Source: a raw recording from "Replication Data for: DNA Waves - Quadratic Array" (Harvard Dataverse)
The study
The authors push solutions of purified, fluorescently stained DNA by pressure through a square array of fixed micropillars and film them by widefield fluorescence. DNA length, concentration, buffer and pressure vary between recordings. There are no cells or enzymes.

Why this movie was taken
It is one condition of that series, not chosen for what it shows, and may be uneventful. Phage lambda DNA (48.5 kbp), 400 ng/µL in 5x TE with beta-mercaptoethanol (inferred 3%), nominal pressure 250 mbar; when pressure was switched on or off is unknown. Field: mid-array (inferred from the file name). Grey is DNA-bound dye (YOYO-1 per the paper); brightness roughly follows local DNA amount and illumination. Pillars (pitch about 18 µm) and walls are dark. Single molecules are not resolved. 4x objective, about 4 µm per pixel (inferred). 450 consecutive raw frames, 21.0 ms apart, exposure 19 ms, covering 55.27 to 64.72 s of a 120 s recording. Flow direction is not recorded, and fluid can pass several pillars between frames. Contrast is fixed within this movie (gamma 0.8), so brightness is not comparable with other movies.

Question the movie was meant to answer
At this pressure, how is DNA fluorescence distributed across the pillar array, and does that distribution change over time?

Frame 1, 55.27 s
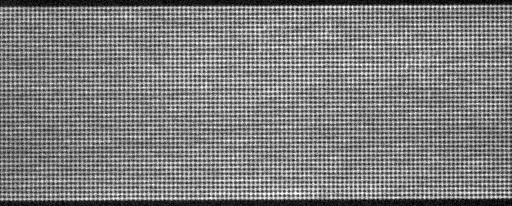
The system is a crowded solution of phage lambda DNA, a 48.5 kbp double helix about 16 µm long when straight but coiled to roughly a micrometre at rest. At 400 ng/µL the coils should overlap well beyond the dilute limit, so neighbouring chains interpenetrate and the solution is expected to be viscoelastic. YOYO-1 slides between the base pairs and reports local DNA amount, while beta-mercaptoethanol limits light-driven damage to dye and DNA.

As pressure pushes the solution between pillars, chains should stretch in the gaps and recoil in the wider spaces. If they are deformed faster than they relax, elastic stress builds up. In other work on polymer and DNA flows through pillar arrays, that stress has produced instabilities, depleted zones and travelling concentration waves. The experiment asks whether this happens at 250 mbar.

Right now DNA fills the array from wall to wall, with signal in every visible gap and brightest where lanes cross, probably because the open fluid there is widest. Only faint streaks run along the channel, perhaps slight DNA unevenness drawn out by flow; the broad shading could be illumination. No strong bands or depleted zones stand out, and one frame cannot show whether the solution is moving.

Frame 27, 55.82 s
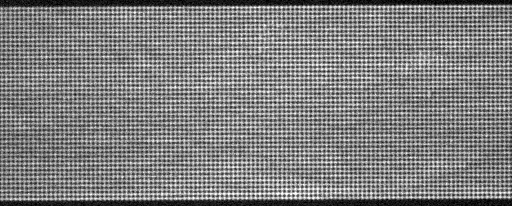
The DNA solution is flowing along the channel and carrying small concentration differences with it. Faint streaks in the mid-channel lanes drift at roughly 0.7 mm/s toward the end of the field nearer the bright patch in the upper array, so that end is downstream. A recording of this field at 25 mbar drifts the same way in steps far shorter than a pillar spacing, so aliasing is unlikely to have reversed it. If the streaks ride with the fluid, a chain passes a pillar about every 25 ms, against a relaxation time of about 1.4 s reported for lambda DNA (PMC10893274), so it should stay stretched between pillars.

From about 55.5 s, dim slanting bands form near the lower wall, one at mid-field and one, tilted the other way beside richer fluid, toward the downstream end. DNA there is about a tenth below the local average. Elastic stress shared between lanes could sort chains this way, but inherited unevenness is not excluded.

A few small bright patches hold their places and are also bright at 25 and 1000 mbar, so they are probably fixed irregularities in the array, perhaps holding some DNA. DNA still fills every lane.

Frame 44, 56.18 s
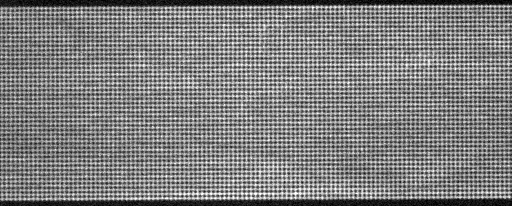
The DNA solution sorts more clearly and then ships the result downstream. Near the lower wall, the dim slanting band at mid-field gathers into a compact DNA-poor parcel, about a tenth below the local average, and starts to move off at about 0.5 mm/s. Just upstream of it a richer patch builds, so by about 56.15 s the two meet across a distinct slanting border. Diffusion of crowded coils could not move a parcel this size so quickly, so flow is carrying it. It travels a little slower than the mid-channel streaks, perhaps because fluid near the wall is held back or because the parcel is a pattern that the fluid passes through.

The bright patch in the upper array hardly changes, and the brightening against the lower wall weakens no more than ordinary lanes nearby do as uneven fluid passes. Both fit fixed irregularities seen through a varying solution better than DNA coming and going.

The slanted border, spanning many lanes, could mean that entangled chains share elastic stress between lanes, but stress is not measured and there is no repeating wave. No lane empties.

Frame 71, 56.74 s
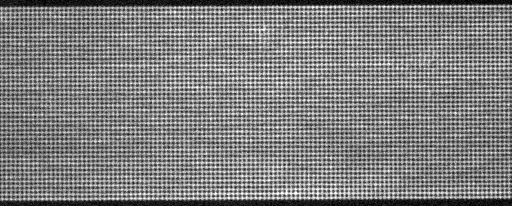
The DNA-poor parcel near the lower wall does not mix away; the flow carries it downstream. It leaves mid-field and travels about 0.24 mm in this half second, near 0.5 mm/s, staying well below the local average as it goes, so the evening-out at mid-field is transport rather than local recovery. Because the parcel stays compact over a dozen pillars, lateral mixing between lanes must be slow compared with the passage time.

Ahead of it, toward the downstream end, a thin richer streak slants the opposite way to the earlier mid-field border until about 56.5 s, and dimmer lengthwise streaks pass through the downstream half of the upper array. The lengthwise streaks suit passive transport; the two tilts also resemble, far more weakly, the crossing bands in a 1000 mbar recording of this field, where an elastic origin is likelier.

The patch in the upper array loses contrast to a minimum near 56.65 s while a small spot near the upper wall and the brightening against the lower wall stay put. Such swings are no larger than in ordinary lanes, so they need no capture of DNA. DNA still occupies every lane.

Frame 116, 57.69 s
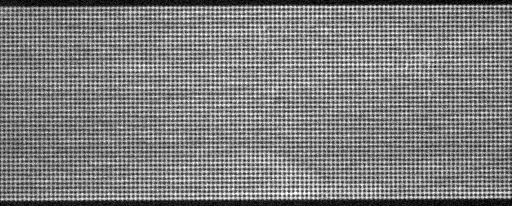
The DNA-poor parcel reaches the downstream end of the field and leaves it, while a new enrichment is born at mid-field. Near the lower wall the parcel arrives as a dim slanting streak around 57.1 s and has mostly gone by about 57.4 s. Almost together, a second dim patch deepens in the upper array at the same end, also about a tenth below the local average, creeping at only about 0.2 mm/s. A band that moves so much slower than the mid-channel streaks is not simply carried by the fluid; stretched, entangled chains may be building it in place.

From about 57.5 s a richer slanting streak grows near the lower wall at mid-field, close to where the dim band formed earlier, and meets dimmer fluid across a border reaching toward the wall. Rich and poor bands arising in turn at one place suggest a local origin, but two cases do not establish a rhythm, and uneven fluid arriving with the flow remains possible.

The patch in the upper array and the brightening at the lower wall stay at their sites, while the spot near the upper wall fades late. Every lane still holds DNA.

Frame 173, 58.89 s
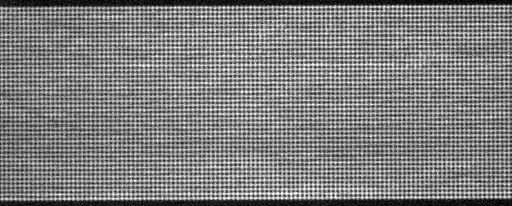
The richer patch near the lower wall leaves mid-field by moving, not by fading where it stood. It spreads across more lanes and travels downstream at about 0.8 mm/s, staying about 5% above the local average, until it passes out of the field near 58.7 s. That matches the drift of the mid-channel streaks, so here the flow is probably carrying a parcel of DNA-rich fluid. The sharp border is lost within about 0.3 s because the parcel departs and broadens, not because the chains have relaxed: their reported relaxation time of about 1.4 s is longer (PMC10893274).

Behind it, slightly dimmer fluid fills the same part of mid-field around 58.3 to 58.9 s, too weakly to make a border, and a dim patch appears in the upper array at the downstream end late in the interval. Sorting therefore continues, only more faintly.

The brightening against the lower wall persists, and the patch in the upper array stays distinct until about 58.8 s before starting to weaken. Both keep their sites, as fixed irregularities would. DNA still fills every lane.

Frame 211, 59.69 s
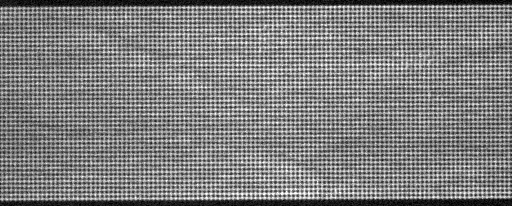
The DNA solution sorts in several places at once. In the upstream part of the upper array, a richer slanting streak grows from about 59.2 s to nearly a tenth above the local average, with a dimmer one just downstream of it. It creeps at only about 0.2 mm/s while the mid-channel streaks move at about 0.7 mm/s, so fluid is probably passing through a band that is being built there.

Near the lower wall, a richer streak with the same tilt appears at mid-field around 59.3 s and again near 59.65 s, facing dimmer fluid across a slanting border. Farther downstream by the same wall, another richer streak slants the opposite way. Both tilts therefore occur in the lower half alone, which sheared parcels in a single flow profile would not easily give. In other work, square pillar arrays at high flow speed show a diamond pattern of DNA-rich waves in two orientations (PMC10893274); a weak, local form of that is a plausible reading, though stress is not measured.

The patch in the upper array and the spot near the upper wall brighten again at their fixed sites. No lane empties.

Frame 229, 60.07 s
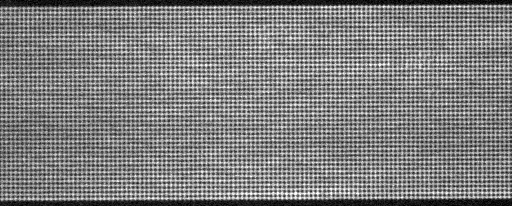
The DNA solution carries away one enrichment while another lingers. Near the lower wall, the richer patch keeps its slanting border at mid-field until about 59.8 s, then moves downstream by some 0.3 mm before the end, so the evening-out there is departure rather than recoil. The chains, with a reported relaxation time of about 1.4 s (PMC10893274), would not have relaxed in so short a time.

The richer slanting streak in the upper array barely moves until about 59.9 s, creeping at about 0.2 mm/s, and then begins to shorten as a small rich spot separates at its downstream end. Growth nearly in place followed by release downstream looks like accumulation and shedding. In other work, DNA accumulates in vortices between the pillars and is shed periodically (PMC10893274), but that detail is not resolved here.

Toward the downstream end, the oppositely tilted richer streak near the lower wall persists throughout. The strip against that wall at mid-field and the patch in the upper array keep their sites, as fixed irregularities would. No lane empties.

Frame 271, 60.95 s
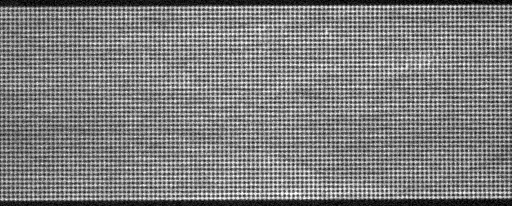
The DNA solution reverses its contrast near the lower wall: behind the departing enrichment, DNA-poor bands take its place. The rich patch moves on downstream and weakens, while a dim slanting band forms at mid-field by about 60.3 s, is clearest near 60.5 to 60.65 s, and then moves downstream itself. Nearer the downstream end, a second dim band, tilted the opposite way, deepens through the interval and reaches the edge of the field. With the rich patch between them, the two dim bands make a shallow V.

Bands forming again at mid-field, sometimes rich and sometimes poor, favour a local origin over randomly arriving parcels, which should form borders anywhere along the channel. A pillar defect or a stagnant pocket beside the wall might let stretched, entangled chains collect and release there, but neither is shown. The dim bands may be fluid left poorer after a release.

The patch in the upper array becomes more distinct at its fixed site, while the small spot near the upper wall is close to its faintest around 60.75 s. The contrast stays near a tenth, and DNA fills every lane.

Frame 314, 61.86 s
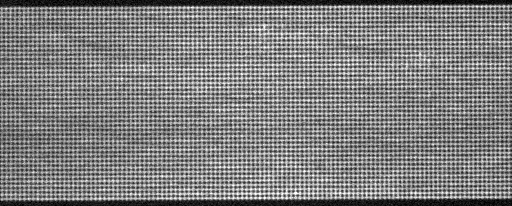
The DNA solution starts sorting in a new place. In the upstream part of the upper array, a DNA-poor slanting band appears at about 61.4 s and by 61.8 s lies about a tenth below the local average. It creeps downstream at only about 0.2 mm/s, much slower than the mid-channel streaks, so it is probably being built where it stands. A second dim streak begins at about the same time in the upstream lower-middle lanes, but it lengthens and travels faster, more as carried fluid would.

Near the lower wall, contrast changes sign at the downstream end: the dim band leaves and a richer streak with the same tilt follows from about 61.1 s. At mid-field a faint richer band runs down toward the wall from about 61.4 s. Poor and rich bands succeeding each other with one tilt suggest a standing path that the flow feeds, rather than unrelated parcels, though its cause is not visible.

The patch in the upper array fades after about 61.25 s without moving, and the strip against the lower wall dips near 61.55 s and partly recovers. Every lane keeps its DNA.

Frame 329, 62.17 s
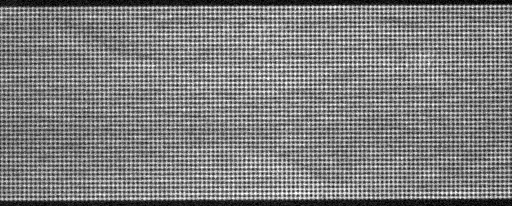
The DNA solution keeps building contrast in both halves of the channel. The DNA-poor slanting band in the upstream upper array, already present when the interval opens, lengthens and stays about a tenth below the local average while creeping downstream at roughly 0.2 mm/s. From about 62.0 s a weaker dim band forms near the lower wall at mid-field beside the richer patch, restoring the slanting border with the same tilt.

Fluid carried at the speed of the mid-channel streaks would have crossed the upper band's length within the interval, so the band is probably a pattern that the fluid flows through. Stretched, entangled chains passing stress obliquely between lanes could hold such a pattern. Simple shear of parcels is a weaker explanation, since a flow fastest at mid-channel should tilt them oppositely in the two halves, but stress is not measured.

Meanwhile a long dim streak in the lower-middle lanes runs steadily downstream, as passively carried fluid should. The spot near the upper wall and the patch in the upper array keep their sites with changes no larger than in ordinary lanes. Every lane keeps its DNA.

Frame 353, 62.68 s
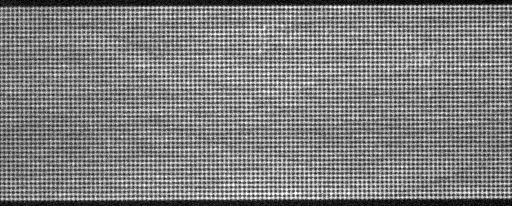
The DNA solution releases the DNA-poor bands it had built. In the upper array the dim slanting band holds near its site until about 62.4 s, then shortens into a compact parcel and moves off downstream at about 0.6 mm/s, still well below the local average at the end. The change from creeping to moving nearly as fast as the mid-channel streaks suggests that the band was held in place and then let go. Its poorer fluid is carried on rather than mixed away.

Near the lower wall, the weaker dim band at mid-field departs earlier, moving downstream and thinning from about 62.2 s until it is hard to find after about 62.5 s. The two halves release separately, so if entangled chains pass stress across the channel the coupling is probably loose.

A thin richer line lies along the lower edge of the upper band, perhaps DNA displaced from it. The small spot near the upper wall gains contrast toward the end, and the patch in the upper array and the strip against the lower wall keep their sites. Every lane keeps its DNA.

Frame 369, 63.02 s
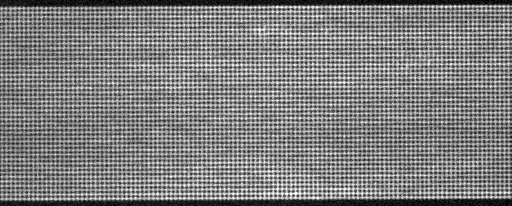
The DNA solution mainly transports what it has already sorted. The DNA-poor parcel released in the upper array travels on toward mid-field at roughly 0.6 mm/s, growing longer and fainter as it goes, which is what shear along the lanes should do to a parcel of poorer fluid. A long dim streak in the lower-middle lanes is likewise carried downstream. Neither needs active sorting at this stage.

Near the lower wall, a faint pair of richer and dimmer streaks slants toward the downstream end at about 62.8 to 62.9 s, with the tilt seen there before, and then weakens. No strong border forms at mid-field, although slightly richer fluid shows above the wall by the end.

The small spot near the upper wall is at its clearest around 62.83 s, just as the patch in the upper array weakens. Both stay exactly at sites that are also bright in other recordings of this field, so a fixed irregularity seen through passing fluid explains them without capture and release. The brightening against the lower wall also stays put, as drifting wall fluid should not. Every lane keeps its DNA.

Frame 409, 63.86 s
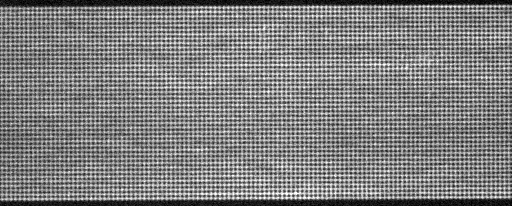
The DNA solution swaps an enrichment for a depletion near the lower wall. A short DNA-rich streak brightens at mid-field around 63.3 to 63.4 s, to about a tenth above the local average, then slips downstream and weakens. From about 63.46 s a DNA-poor slanting band takes shape just upstream and is still strengthening at the end. The band hardly moves for its first 0.3 s while fluid in the mid-channel lanes drifts at about 0.7 mm/s, so it is probably being made on the spot rather than delivered.

A release of DNA-rich fluid that leaves poorer fluid behind would give this order, as when stretched, entangled chains gather in slow pockets and then wash out. A rich and a poor parcel arriving in sequence would look similar but should not pause.

A separate short rich streak passes through the upper-middle lanes toward the downstream end until about 63.7 s. The patch in the upper array dips near 63.65 s and is distinct again at the end, always at its fixed site. The brightening against the lower wall persists, and every lane keeps its DNA.

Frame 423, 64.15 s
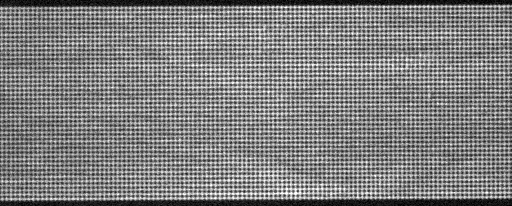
The DNA-poor band near the lower wall at mid-field reaches full strength, about a tenth below the local average, and begins to move. It faces richer fluid across a slanting border that runs down toward the persistent brightening at the wall. It creeps downstream at first by a few pillars, slower than the mid-channel streaks, which again suggests a pattern held near its site rather than a parcel simply swept along. Bands have formed here repeatedly at uneven intervals, both rich and poor, as a fixed disturbance acting on stretched, entangled chains could produce.

Downstream along the same wall, a second dim band develops with the opposite tilt, and from about 64.05 s a DNA-rich patch gathers between the two. The opposite tilts so close together argue against a single shear profile shaping both.

In the upper array a dim streak passes downstream but lies along the lanes instead of slanting, so the two halves are at most loosely coupled. The bright patch and the spot there both lose contrast late without moving, no more than ordinary lanes do. Every lane keeps its DNA.

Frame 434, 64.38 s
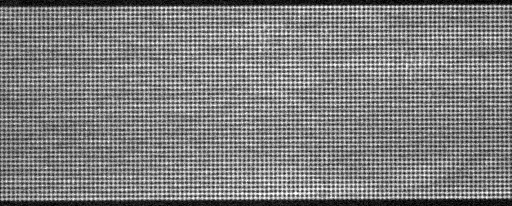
The DNA solution carries its new bands downstream along the lower wall. The DNA-poor band leaves mid-field, so the border there softens by transport rather than by diffusion or relaxation of the chains. Ahead of it a DNA-rich patch, about a tenth above the local average, advances by roughly six pillars, near 0.5 mm/s. That is somewhat slower than the mid-channel streaks, so the patch may be in slower fluid near the wall or may be a pattern that chains pass through. The motion is gradual from frame to frame and runs in the same direction as the general drift, so aliasing is an unlikely cause.

Ahead of the rich patch lies a second dim band, clearest around 64.24 s and tilted opposite to the mid-field one, so poor, rich and poor fluid follow each other along the wall. This is the nearest thing to a wave so far, but it covers only part of the channel and does not repeat regularly.

The brightening against the wall and the patch in the upper array stay at their fixed sites. Every lane keeps its DNA.

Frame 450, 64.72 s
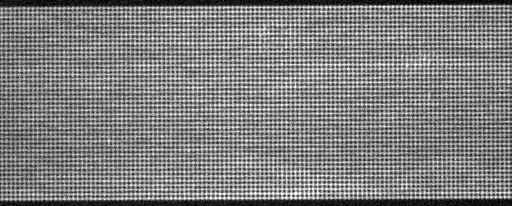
The DNA solution sends its enrichment on downstream while mid-field starts to build again. The DNA-rich patch above the lower wall keeps travelling at about 0.5 mm/s until roughly 64.6 s, losing contrast as it goes, and slows only when it is almost too faint to follow. It is therefore best read as a parcel being carried and spread out, in fluid somewhat slower than mid-channel.

From about 64.5 s, richer fluid gathers again above the brightening at the wall and forms a short slanting border, clearest near 64.66 s and softening at the end. Recurring so soon at this site, it strengthens the case for a fixed disturbance. Stretched, entangled chains might collect there and be shed along the lanes, but neither stress nor shedding is shown.

The upper-array patch and the spot near the upper wall keep their fixed sites. Over the whole recording, DNA has filled every lane, with weak, irregular bands that form slowly at a few favoured places and are then carried downstream.

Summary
The system is a crowded solution of stained phage lambda DNA, about four times its overlap concentration in a related study (PMC10893274). Mid-channel streaks drift at about 0.7 mm/s toward the end of the field nearer the upper-array bright patch. If they ride with the fluid, chains pass a pillar roughly every 25 ms, against a reported relaxation time near 1.4 s, so they should stay stretched and elastic stress could build; stress was not measured here.

From 55.27 to 64.72 s, DNA filled every lane. Weak slanting bands, about a tenth richer or poorer than the local average, formed repeatedly near the lower wall at mid-field (strongest near 56.15, 57.7, 59.3 to 59.8, 60.6, 62.1, 63.4 and 64.1 s) and in the upstream upper array (59.2 to 60 s and 61.4 to 62.4 s). Several crept at about 0.2 mm/s while they grew and then moved off at 0.5 to 0.8 mm/s. Bands near the lower wall at the downstream end tilted the opposite way. Three brighter sites never moved.

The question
At the nominal 250 mbar, DNA fluorescence is nearly uniform across the array, with fine lengthwise streaks, a few fixed bright sites and weak bands. The distribution does change: rich and poor bands form at favoured places and are carried downstream, while total fluorescence stays constant. No lane empties and no regular device-wide wave appears. The 56.18 and 64.15 s frames show poor bands, 57.69 s a rich one, and 55.27 s the near-even state.

The same field at 25 mbar shows only faint drift in the same direction and no bands, while at 1000 mbar strong crossing bands fill it. Display contrast differs between recordings, so amplitudes cannot be compared exactly, but the order suggests that 250 mbar lies near the onset of wave formation. The movie answers the question for 9.5 s; it cannot give the true fluid speed or say when pressure was switched.

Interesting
1. Bands seem to be held while they grow and are then released, repeatedly near the same places. At mid-field the time average keeps a standing slanted step of roughly 7%, where the 25 mbar recording has only a smooth gradient. Stretched chains may collect in slow pockets and wash out, as accumulation and shedding between pillars does in other work (PMC10893274). I am fairly sure of the recurrence and the two speeds, unsure of the cause. Image that site at high magnification, reverse the flow, and compare with dilute DNA.

2. The upper-array patch, the spot near the upper wall and the brightening against the lower wall vary no more than ordinary lanes and sit at the same sites at 25 and 1000 mbar. They are probably fabrication irregularities, possibly with some lodged DNA, rather than DNA exchanging with the flow. I am fairly sure of this. Flush with buffer and image the empty array to check.

3. Averaging along single lanes reveals a ripple too faint to see by eye: about 1% contrast, 1.5 cycles per second, 0.3 mm long, moving upstream at about 0.4 mm/s, with adjacent lanes in opposite phase. It is not detected at 25 or 1000 mbar. It could be an elastic oscillation passed between lanes, but my confidence is low. Film at a higher frame rate and magnification to exclude aliasing and vibration.

